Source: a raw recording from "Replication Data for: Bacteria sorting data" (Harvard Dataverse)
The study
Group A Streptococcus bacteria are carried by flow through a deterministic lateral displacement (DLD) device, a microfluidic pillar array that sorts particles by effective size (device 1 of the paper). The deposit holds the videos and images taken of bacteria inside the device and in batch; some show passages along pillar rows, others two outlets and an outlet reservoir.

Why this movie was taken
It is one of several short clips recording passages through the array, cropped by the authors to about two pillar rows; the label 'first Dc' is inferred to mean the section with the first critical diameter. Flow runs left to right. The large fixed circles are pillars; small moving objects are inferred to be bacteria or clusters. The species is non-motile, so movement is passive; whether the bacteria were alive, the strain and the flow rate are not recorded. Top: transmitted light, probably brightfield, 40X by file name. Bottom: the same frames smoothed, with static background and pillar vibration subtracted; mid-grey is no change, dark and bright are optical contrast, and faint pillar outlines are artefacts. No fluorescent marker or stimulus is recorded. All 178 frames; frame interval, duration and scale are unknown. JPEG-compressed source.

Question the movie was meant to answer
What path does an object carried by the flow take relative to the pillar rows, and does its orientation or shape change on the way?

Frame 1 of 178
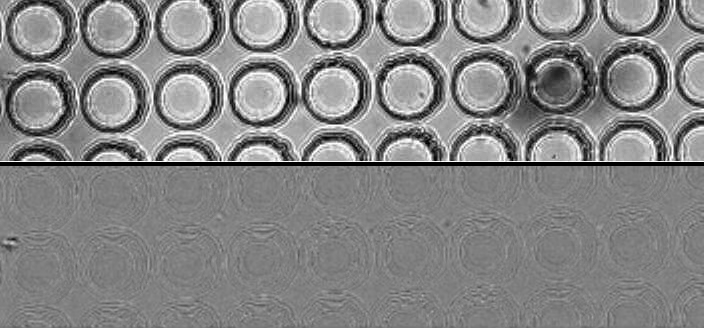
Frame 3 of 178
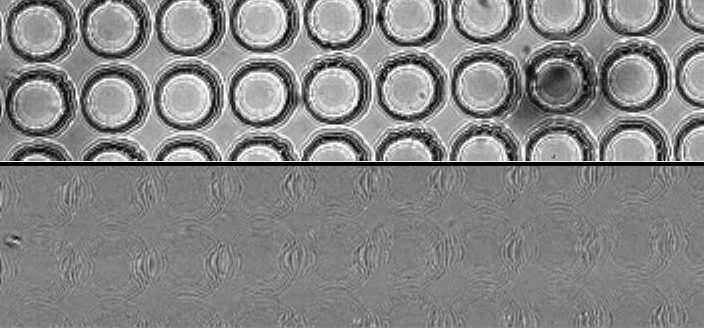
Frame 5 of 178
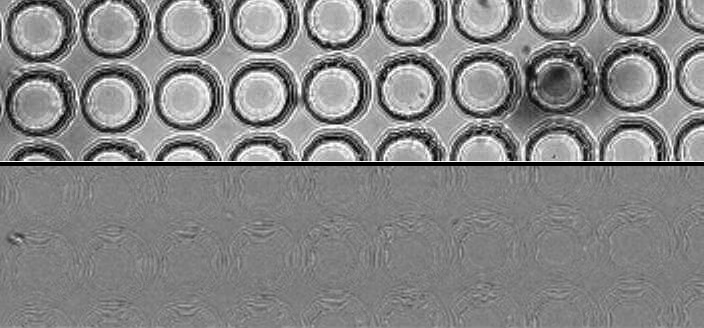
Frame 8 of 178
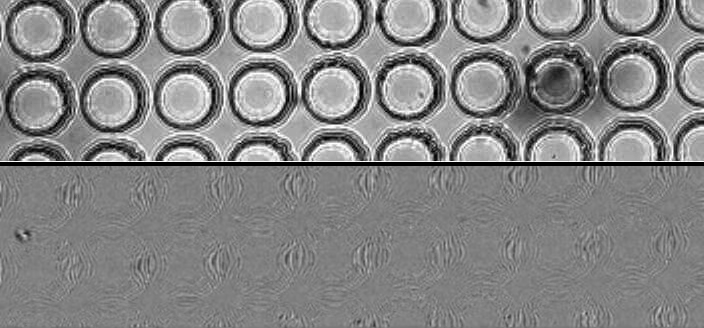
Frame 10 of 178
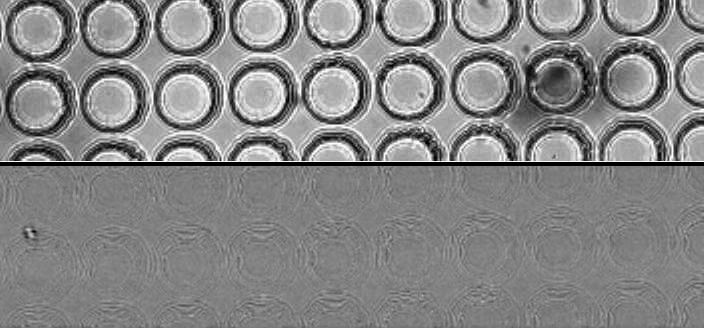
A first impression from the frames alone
The unit keeps its height although it appears to run mid-gap, without visible contact with the pillar below. Seen: the track rises by about the same 4% of a spacing per pillar as the row, while the unit's centre stays near the middle of the visible gap. Known: in classical bumping, the object is pushed back by close approach to the pillar below. An object at mid-gap should instead follow its streamline and sink slowly relative to a tilted row. Inference: either the dark optical rims hide a much smaller true clearance, or a tumbling chain sweeps a larger radius than its centre suggests, or the local flow runs partly along the rows. The last option would mean that following the row is not evidence of bumping.

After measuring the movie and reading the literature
A sorted bacterial cluster is most likely ordinarily bumped
A bacterial cluster that seemed to float mid-gap without touching pillars is most likely held in its lane by ordinary pillar bumping, because its body is about as large as its estimated clearance and three fainter objects in the same movie show that mid-gap flow does sink across the pillar rows; contact itself was not seen.

In a deterministic lateral displacement array, pillar rows are tilted slightly to the flow. A small object follows its streamline and slowly crosses the rows; a large one is pushed back at every pillar and follows the row. The first reader saw a bacterial unit follow the row while apparently floating mid-gap, and asked whether it is bumped at all.

What could not be tested comes first: contact was not resolved, and sizes, depth and flow rate are unknown.

The row-following is real for this one unit. Rows rise about 4.2%, and between pillars, where the view is clear, its height changes by -0.36 ± 0.63 px per pillar over seven gaps. With the last gap, beside a soiled pillar, this becomes -0.58 ± 0.54. The main objects of three of three other clips also keep their lane.

The mid-gap position is largely optical. Over each crest the dark rims hide all but a thin central band, and lower-running objects also read near mid-gap at most crests. In clear space the unit sits at about 33 px, below the 37 px mid-gap line. A two-dimensional Stokes model maps this to a clearance of about 5-7 px, while the unit's apparent half-length is 7.6 px and half-width 6.1 px, blur included. Near-contact is plausible.

Does the flow run along the rows? Three of five faint chains in this clip sink, two of them clearly: -1.80 ± 0.28 and -1.87 ± 0.41 px per pillar, close to the model's -1.1 to -1.6. They persist in raw frames, and time-shuffling gave two such chains in 0 of 500 trials. Drifts through the row appear at three gaps. The flow therefore crosses the rows near mid-gap and between pillars.

The control has limits. All sinkers lie above 35 px, mostly higher than the unit. The other two faint chains here, and nine of nine in the other clips, run at 24-31 px and do not sink. They may be smaller objects bumped closer to the wall, as the model allows, but this is untested, so faintness is no proof of sub-critical size. In the other clips the flow direction was not tested. A compact object in one clip fits the contact account only if the wall lies near 31 px.

Of the reader's three options, hidden clearance is best supported (about 80% for ordinary bumping), tumbling may contribute, and flow along the rows is unlikely here. The nearest opened paper, PMC5052630, already describes displacement, zigzag and orientation-dependent effective size; only a per-pillar measurement of one unit is added. The authors label this clip 'displaced'; their paper was not available. A pillar-to-pillar alternation elsewhere is probably vibration aliasing.

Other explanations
1) Local flow runs partly along the rows at the unit's height. About 8%. Against: 3 sinking tracers above 35 px and row crossings at 3 gaps in this movie; a net flow crossing the row in both places should cross at heights between (inference, 2D). For: no faint chain at 24-31 px sinks (0 of 11, all movies), and the array looks row-shifted (columns lean about 0.7 degrees from image vertical, rows tilt 2.4 degrees; fits), a layout for which the model gives transverse/axial flow of 0.036-0.048 under axial forcing. In the other three movies it is not tested.
2) Tumbling enlarges the swept radius. About 35% as a contributor within bumping. For: orientation varies over the whole range; axes 15.2/12.2 px. Against: half-width alone (about 6 px) is nearly enough, and the compact object in other4 (8.7 by 7.0 px, trough 32.2) is displaced too. That object also strains the contact account: its half-length of 4.4 px fits the clearance only if the wall radius is near 31.
3) A point-like object on a mid-gap streamline. Less than 3%: it should sink about 1.5-1.9 px/pillar; the unit's interval excludes this.
4) Lift, charge or depth effects enlarge the effective size. About 10%; not testable.

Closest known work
Nearest opened: PMC5052630 (passages; red blood cells in DLD). Same: whole trajectories in displacement versus zigzag, with orientation/tumbling changing effective radius. Differs: red cells with simulation; no bacterial chain, no rim-hidden clearance. Left as new: only a per-pillar measurement for one streptococcal unit, no new principle.
PMC13118485 (passages; microsphere clusters, a Lund group). Same: displacement versus zigzag of clusters; says rhombic arrays have anisotropic permeability; cites 'Size-based sorting of dynamic bacterial clusters' (Lab Chip 2026, not available here). Differs: outlet statistics.
PMC8951003 (passages; rod-shaped E. coli versus minicells). Same: bump mode as exclusion from the first streamline. Differs: outlet counts.
PMC6288093 (passages): zigzag E. coli in cascaded DLD.
PMC4785430, PMC10972160: abstracts only.

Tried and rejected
Clearance read directly at crests: rejected, rims and fringes bias objects toward mid-gap. Simple peak linking of faint objects: too insensitive in the upper lane; replaced by motion-matched trough detection. Greedy linking can swap neighbours; one rising chain (other3, 0.59 ± 0.56) is probably such a swap; a time-shuffle null was run. Claim in my first draft that fainter objects are smaller and therefore cross the rows: withdrawn, 11 of 14 faint chains do not sink. A check returned nothing and was rerun as 18; a check stopped on a script error after the main movie and was completed in 27. Alternation as tumbling: not accepted.

